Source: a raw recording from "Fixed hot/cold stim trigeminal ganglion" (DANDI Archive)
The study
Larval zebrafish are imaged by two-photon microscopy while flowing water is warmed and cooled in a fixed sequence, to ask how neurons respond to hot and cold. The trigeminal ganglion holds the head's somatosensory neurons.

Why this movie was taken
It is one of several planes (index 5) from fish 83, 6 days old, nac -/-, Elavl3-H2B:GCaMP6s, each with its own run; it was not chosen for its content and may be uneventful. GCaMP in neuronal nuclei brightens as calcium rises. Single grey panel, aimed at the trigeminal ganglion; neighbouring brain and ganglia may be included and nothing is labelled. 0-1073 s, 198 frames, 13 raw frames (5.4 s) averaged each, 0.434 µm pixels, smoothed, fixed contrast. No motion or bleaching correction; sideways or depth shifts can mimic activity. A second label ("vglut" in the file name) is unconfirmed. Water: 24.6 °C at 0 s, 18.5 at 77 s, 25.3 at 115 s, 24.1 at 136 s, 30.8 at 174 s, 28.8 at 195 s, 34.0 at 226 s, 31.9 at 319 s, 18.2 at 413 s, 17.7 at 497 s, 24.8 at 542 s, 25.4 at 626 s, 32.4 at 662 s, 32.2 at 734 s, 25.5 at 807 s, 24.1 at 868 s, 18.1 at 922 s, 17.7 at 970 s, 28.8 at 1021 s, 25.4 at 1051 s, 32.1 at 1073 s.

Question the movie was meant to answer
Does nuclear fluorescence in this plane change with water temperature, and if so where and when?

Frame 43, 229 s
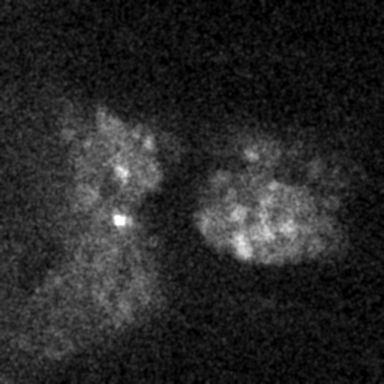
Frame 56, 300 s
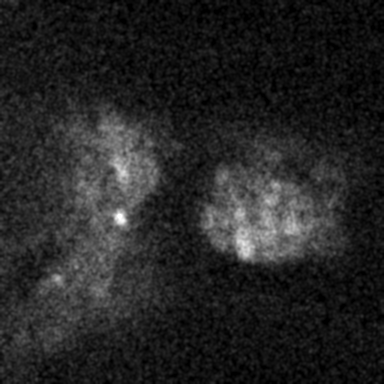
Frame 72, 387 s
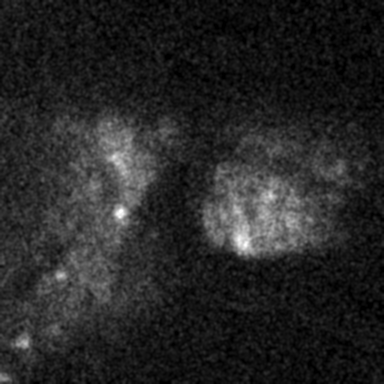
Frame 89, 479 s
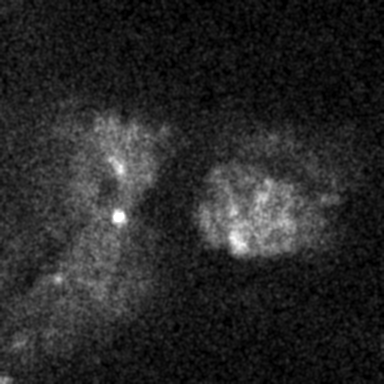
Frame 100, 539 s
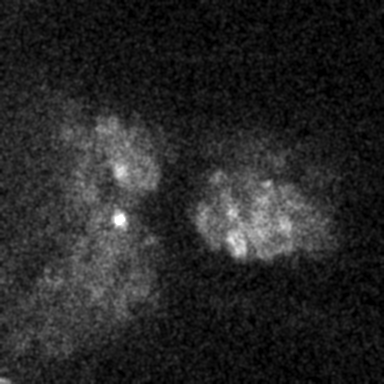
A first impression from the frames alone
A mid-cluster neuron fires short, repeated bursts only in water above about 32 °C. The nucleus is at rest at 207 s and about doubles by 212 s, while the band barely changes. By the notes it flares again at 267, 278, 665, 703-708 and 725 s, always above 32 °C, and stays quiet in matching slices near 25 °C. The bursts occur on warming, on a plateau and during slow cooling from 34 °C, so a threshold on absolute heat fits better than warming rate (inference). Repeated short bursts with near-complete recovery during steady heat differ from a simple sustained or adapting thermosensor. They could be intermittent nociceptor bursting, or touch feedback from heat-provoked struggles. The last warming reaches 32.1 °C only at the end, so its silence there is not a failed trial.

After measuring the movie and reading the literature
Heat-time nerve-cell bursts may follow tissue jerks
A nerve cell in a larval zebrafish head ganglion flared six times, five of them in water above 32 °C, but its three largest flares came with small jerks of the ganglion, and neighbouring cells in another run of the same fish flared three times with bigger jerks in cooler water, so heat alone may not be what drives it; whether movement does is untested.

First, what the data do not settle. Nothing here records movement, and at 5.4 s per frame heat, firing and movement cannot be ordered. This nucleus was not found in any other run, and it stayed quiet at ganglion jumps at 28.6 and 25.1 °C and at a brain jump at 24.9 °C. A movement explanation is therefore an inference.

The bursts themselves are real. After registration and removal of shape-related brightness, one mid-cluster nucleus gives six bursts: five at or above 32 °C, at 212-223, 267-278, 665, 703-708 and 724 s, and a weak one at 746 s and 31.4 °C. No other frame of 198 exceeds 3 SD. Similar cool slices leave it dim, though two bursts lack a close match. Brightness falls over a few frames as calcium would. Averaging hides short events and spreads each over 5.4 s, and clipping flattens the peaks; neither creates them. A depth shift is unlikely but is not excluded for two bursts.

Heat alone explains them poorly. The cell is silent in most hot frames. Three of six bursts, the three largest, begin with ganglion jumps of 1.0-1.2 px on an outline measure; pasting artificial bright cells onto still frames gave at most 0.56 px, so the brightening does not fake the jumps. None of the six, however, passes 3 SD on that measure, and the brain moves clearly at only one.

Neighbouring cells give the stronger test. In three other planes of this fish, lateral cells of the same cluster made 24 bursts: 17 share a frame with a jump, and 19 are at or above 32 °C. Four begin below 30 °C. Three of those, all in plane 0, come with jumps of 2.4-3.8 px at 20.6, 28.5 and 29.5 °C, the first while the water was cooling; the fourth, in plane 3 at 28.3 °C, has no jump. So these lateral cells do not need hot water. Yet 9 of 12 cool jumps drew no burst, against 15 of 35 at or above 30 °C, and the brain jumps at only 4 of 24 onsets. Heat may add to the response, or many cool jumps may be thermal drift.

I favour movement-linked firing, about 55%, over a heat-gated or heat-and-movement cell, about 30%. A rig event is possible: several burst times match between planes 5 and 2, though not plane 0. Which ganglion this is was not established.

No source paper was found. The nearest paper opened shows motor signals suppressing the posterior lateral line (PMC6947483). What remains is a caution: without tail tracking, jerk-linked firing can pass for a heat threshold.

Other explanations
1. Heat-gated neuron or nociceptor bursting above about 31-32 °C, alone or triggering the struggle, or a cell needing both heat and movement: about 30%. For: 6 of 6 bursts at or above 31.4 °C, no burst at three cool jumps, bursts f134 and f138 with no jump, 19 of 24 onsets hot in other planes. Against: silent in most hot frames; 3 of 6 onsets with ganglion jumps; lateral neighbours burst at 20.6 and 28.5 °C in plane 0. At 5.4 s per frame heat, firing and movement cannot be ordered.
2. Unlogged event in the rig (valve, flow, heater): about 8%. For: burst times in planes 5 and 2 fall within one frame at 212, 665, 708, 724 s and weakly 746 s (r 0.43, shift p 0.015). Against: 267 versus 278 s, and plane 0 bursts at 54, 153 and 643 s.
3. Spontaneous bursting by chance in hot periods: about 5%; only two hot periods, p 0.015.
4. Depth or sideways shift: about 2%. The bursts do start with jumps, so it deserves naming, but brightness falls over 2-4 frames without a return jump, and similar cool slices are dim; for f50 and f130 the slice match is poor. Noise or clipping: negligible.

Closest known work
Nearest opened: PMC6947483 (Pichler & Lagnado 2020; passages read): larval zebrafish lateral line, fictive swimming; efferents copy the motor signal and suppress hair-cell release. Same: a head-to-tail mechanosensory periphery whose signals follow the animal's movement. Differs: posterior lateral line, fictive swimming, suppression not bursts, no temperature. PMC5106201 (mouse DRG GCaMP; opened, passages read): mechanical-heat polymodality infrequent in normal animals. Same: whether one ganglion neuron reports heat or mechanics. Differs: mouse, paw, 55 °C, no movement. Not opened, abstracts only: PMC4569702 (Xenopus efferents during swimming), PMC10423815 (head mechanosensory physiology in larval zebrafish). Left as new: only that, in one fish, ganglion bursts concentrated in hot water coincide with tissue jumps, with three bursts in one plane below 30 °C. Ten searches found no larval zebrafish temperature-imaging paper on this ganglion; that absence may reflect the index.

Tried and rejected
Depth artefact: component regression and cool slice matching; unlikely. Whole-image residual maps in a check used components that contained the cell and removed its signal, so they are not evidence on specificity. First motion estimate included the bursting cell; repeated masked (a check failed on a software error). The plane 0-3 motion measures used first included bursting cells; replaced by clipped, brain-only and outline measures with an injection control. The brain-only measure supports few onsets and is reported as contrary. Anatomical identity from cold maps and the nearby arc: not settled. My earlier statement that movement-coupled firing occurs at any temperature was too wide: three cool bursts with jumps, all in plane 0.

